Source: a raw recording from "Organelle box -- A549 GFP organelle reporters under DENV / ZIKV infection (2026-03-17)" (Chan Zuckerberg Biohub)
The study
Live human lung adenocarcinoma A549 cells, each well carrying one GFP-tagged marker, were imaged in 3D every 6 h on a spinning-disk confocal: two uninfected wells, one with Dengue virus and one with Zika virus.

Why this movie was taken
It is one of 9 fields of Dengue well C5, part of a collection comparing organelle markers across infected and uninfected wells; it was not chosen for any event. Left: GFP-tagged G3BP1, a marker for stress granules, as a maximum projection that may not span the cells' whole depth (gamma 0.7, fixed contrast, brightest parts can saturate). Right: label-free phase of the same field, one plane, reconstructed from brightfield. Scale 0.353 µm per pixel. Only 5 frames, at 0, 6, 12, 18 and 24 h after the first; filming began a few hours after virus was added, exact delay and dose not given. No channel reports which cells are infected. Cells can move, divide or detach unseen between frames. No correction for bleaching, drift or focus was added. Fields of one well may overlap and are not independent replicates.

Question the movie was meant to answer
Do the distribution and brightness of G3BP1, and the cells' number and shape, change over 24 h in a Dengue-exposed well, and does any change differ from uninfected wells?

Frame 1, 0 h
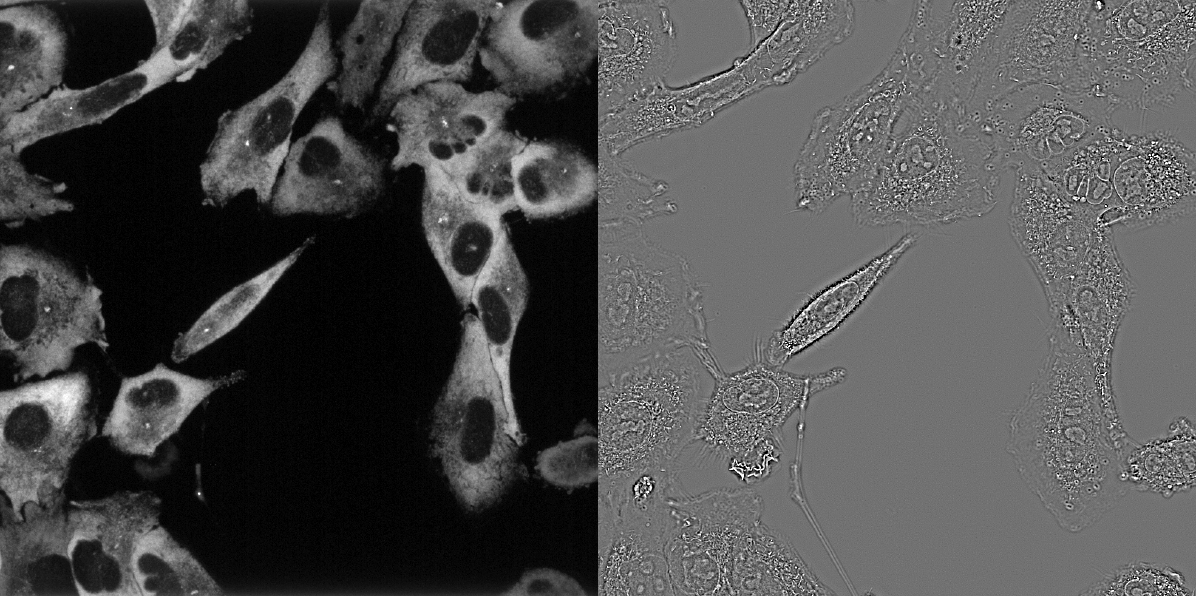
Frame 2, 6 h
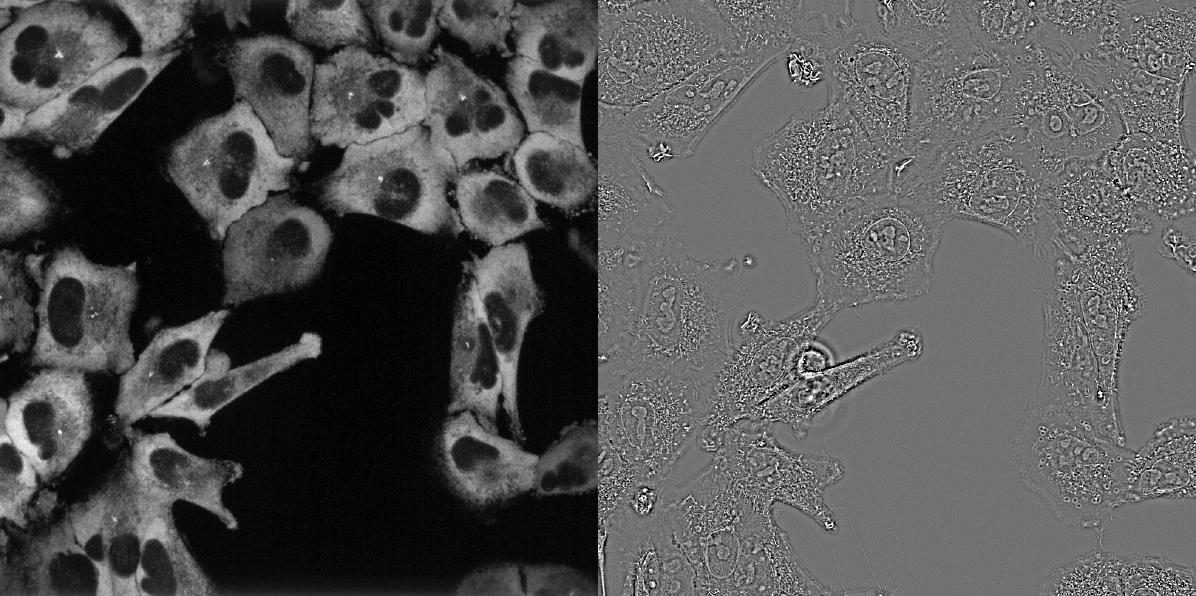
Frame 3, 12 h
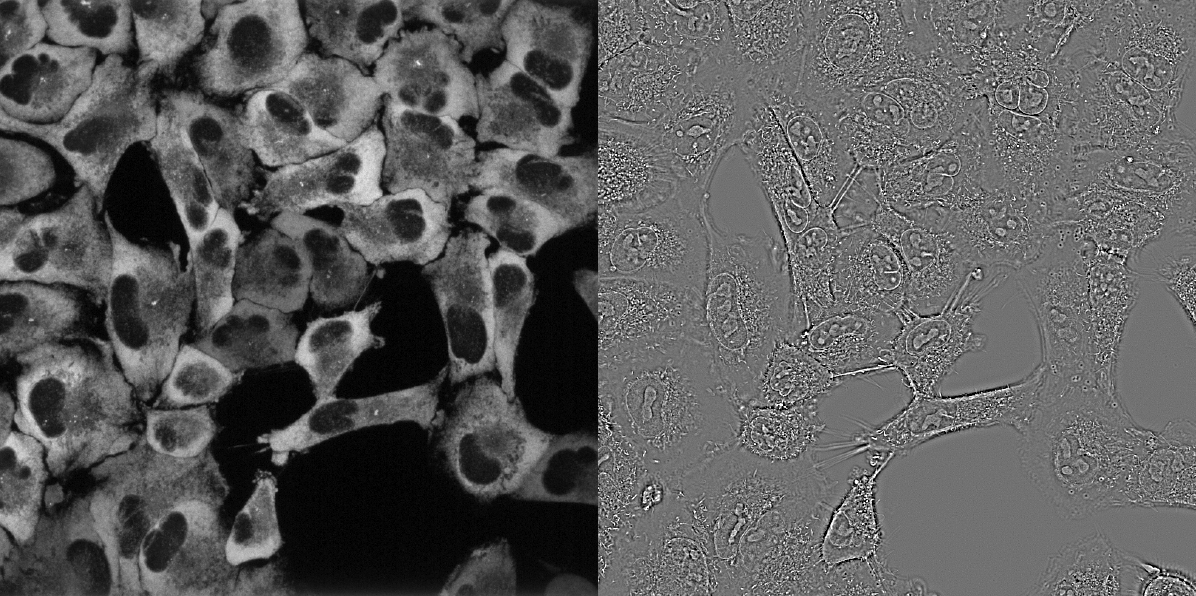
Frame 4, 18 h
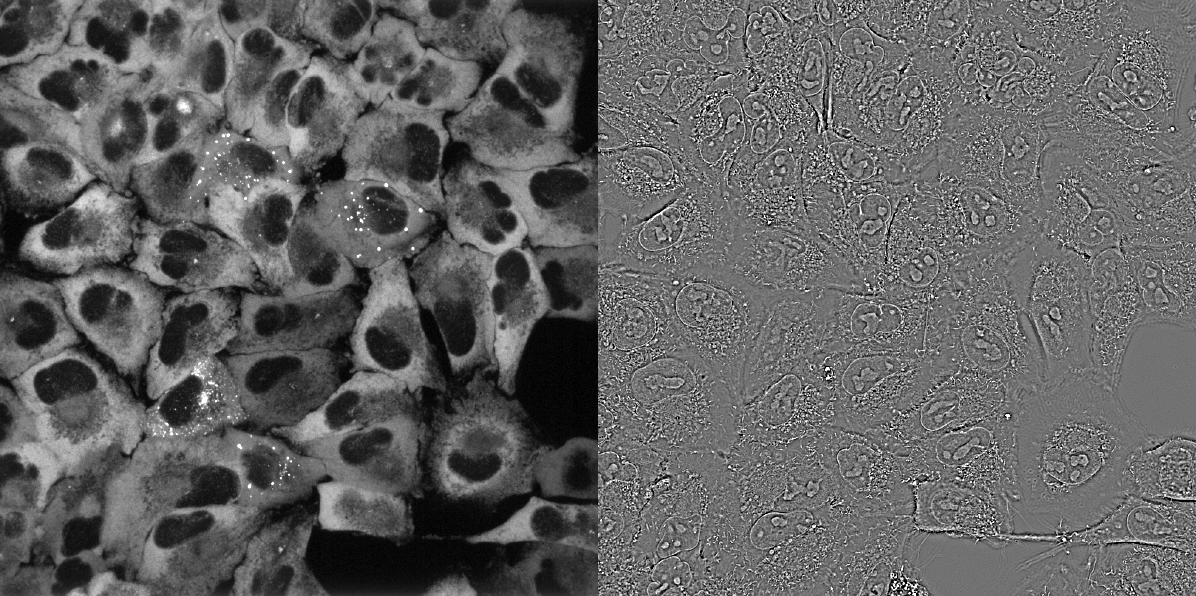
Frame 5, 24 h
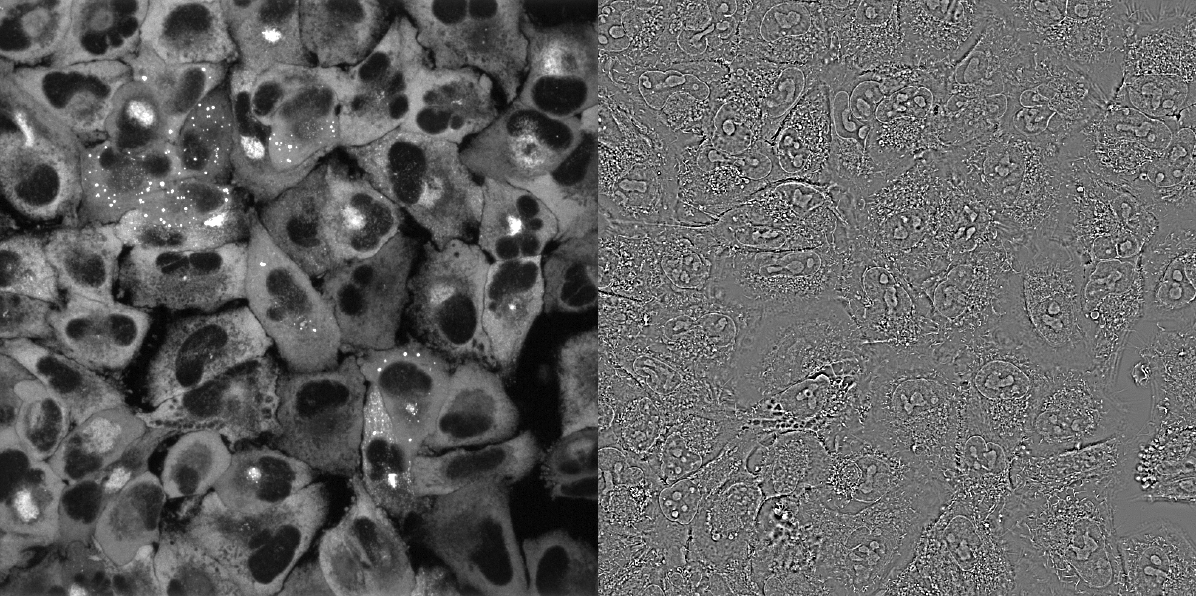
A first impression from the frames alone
Cells concentrate G3BP1 into one juxtanuclear patch late in Dengue exposure. Seen: no cell has a patch at 0-12 h, two have one at 18 h and more than a dozen at 24 h, usually one per cell and often seated in a nuclear indentation. The notes record no such patches in three uninfected fields, even crowded ones, and record them in a second field of this well. Known: flaviviruses gather ER beside the nucleus for replication, and classic stress granules usually scatter. Inference: viral RNA in a replication compartment retains G3BP1. An aggresome-like deposit or granules gathered along microtubules would look alike. Only one Dengue well is compared and no channel marks infection.

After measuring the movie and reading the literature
Stress-granule protein gathers beside nucleus in dengue-exposed cells
In all 3 fields examined from one dengue-exposed well, but neither of 2 uninfected fields, some lung cells late in filming had gathered the stress-granule protein G3BP1 into one bright patch beside the nucleus; whether virus causes it inside those cells is untested.

What is missing comes first. No test here shows that patch cells are infected or that the patch holds ER or viral RNA; that needs staining for dsRNA, NS3, ER, p62 and pericentrin, and more wells. The one proxy available, phase texture under the patch, did not differ consistently. Automatic detectors did not separate the wells cleanly, so patch counts are by eye and not blind.

The patches themselves are there. In the main field none is seen at 12 h, two at 18 h and about 15-17 at 24 h. At 13 of 17 hand-marked sites the core is at least 2.2 times nearby cytoplasm; the other four read 1.1-1.6. Patches are meshed or solid, usually one per cell, and differ in appearance from round scattered granules. They occur in 3 of 3 Dengue fields, all one well, and in 0 of 2 uninfected fields, one per well, including equally crowded frames at 24 h. The one Zika field has granules and loose central clusters but no comparable dense patch. Puncta reach 90-110 per frame at 24 h in the four virus-exposed fields against 17 and 20 in uninfected ones, although one uninfected field reached 32 at 6 h.

In field DENV_4, four of four cells matched by eye, and selected for their later patch, had site ratios of 0.43-0.71 at 18 h and 1.44-2.87 at 24 h. The site therefore brightened, but uninfected cells also look paler beside the nucleus and were not measured. The maximum projection may not span the cell, so a patch out of depth at 18 h cannot be excluded. Projection or saturation is unlikely to create the patches themselves, because the uninfected fields were processed alike and neighbouring cells differ.

The best explanation is late entry of G3BP1 into the perinuclear ER mass where dengue replicates, or a condensate lodged there, at about 45%. A centrosomal or aggresome-like deposit and gathered granules remain live rivals. The nearest opened paper reports G3BP1 with dsRNA and replication membranes in fixed Zika-infected Huh7 cells. Another found G3BP1 with dengue-2 RNA, as puncta. Against this, A549 RNase L-knockout cells showed no G3BP1 enrichment in West Nile or Zika replication organelles. What is left as new is the live timing of one large patch per cell in a dengue-exposed A549 well. The observation is confirmed; retention by viral RNA cannot be judged from these movies.

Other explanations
1) Aggresome-like or centrosomal deposit of GFP-G3BP1, about 25%. For: usually one per cell, nuclear notch, compact; uninfected cells have a tiny bright dot often near the nucleus. Against: much larger, often meshed, not seen in the uninfected fields. Not excluded.
2) Stress granules or RNase L-dependent bodies gathered beside the nucleus, about 20%. For: ZIKV_2 and some DENV_4 cells show a central granule cluster with scattered granules, and some patch cells abut or carry granules; (391,479) in the main movie may be such a cluster. Against: many patches look like one dense mesh or solid body. Co-occurrence per cell was not counted.
3) Well-level stress, handling or dying cells rather than infection, about 8%. For: a single Dengue well, vacuolated cells in DENV_7. Against: not seen in the uninfected wells. Cell health was not measured.
4) Projection, focus, saturation or crowding, about 2% for the patches themselves: display contrast and projection are shared, an equally crowded uninfected field has none, and neighbours in one frame differ. For the fill-in order the risk is larger: the projection may not span the cell's depth, so a patch outside the imaged depth at 18 h could appear to fill in later.

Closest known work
Nearest: PMC6613768 (opened): Zika, Huh7, fixed at one day; G3BP1 strongly colocalises with dsRNA, partly with NS5, and co-purifies with replication complexes. Differs in virus, cell type and lack of a time course. Left as new: the live timing of a single large patch in a dengue-exposed A549 well.
PMC4081823 (opened passages): dengue-2, Huh7, 24 h; G3BP1 colocalises with viral RNA; the Fig S6 caption describes cytoplasmic puncta with 3'UTR signal.
PMC10830107 (opened): A549 RNase L-knockout, West Nile and Zika, 24 h; stress granules in 40% and 10% of cells, viral RNA depleted from them, G3BP1 not enriched in replication organelles. Same parental line, opposite result; dengue localisation not shown in the passages read.
PMC10754076 (opened passages): live ER convergence into perinuclear replication compartments for Zika, dengue also perinuclear; the passages returned do not mention G3BP1.
PMC5225315 (opened passages): dengue and Zika suppress stress granules, which makes the scattered granules seen here unexpected.
PMC12282152 (abstract only): an arterivirus recruits G3BP1 to replication sites.
PMC7008361 (abstract only): RNase L-dependent bodies, small punctate granules.

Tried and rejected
Five automatic patch detectors also fired on bright cytoplasm between dark nuclei, in uninfected fields too: at ratio >1.4 and 24 h, Dengue fields gave 18, 12 and 11 hits, Zika 1, uninfected 7 and 14; at >1.6, Dengue 12, 5 and 6, Zika 1, uninfected 1 and 4. The texture-filtered version gave 40, 22 and 29 for Dengue, 7 for Zika, 17 and 33 for uninfected. So no automatic count separates the wells cleanly, and the contrast rests on inspection.

Absolute brightness also failed: area above 0.7 at 24 h was 165, 41 and 78 µm² in Dengue, 8 in Zika, 0 and 91 in uninfected.

Phase texture under patches: no consistent difference.

Not done: blind scoring, per-cell co-occurrence of patches and granules, the 18 h site ratio in uninfected cells. A folder other10 that I had not opened was present and was not read. DENV_1, ZIKV_0, uninfected2_3 and uninfected1_8 were not opened.

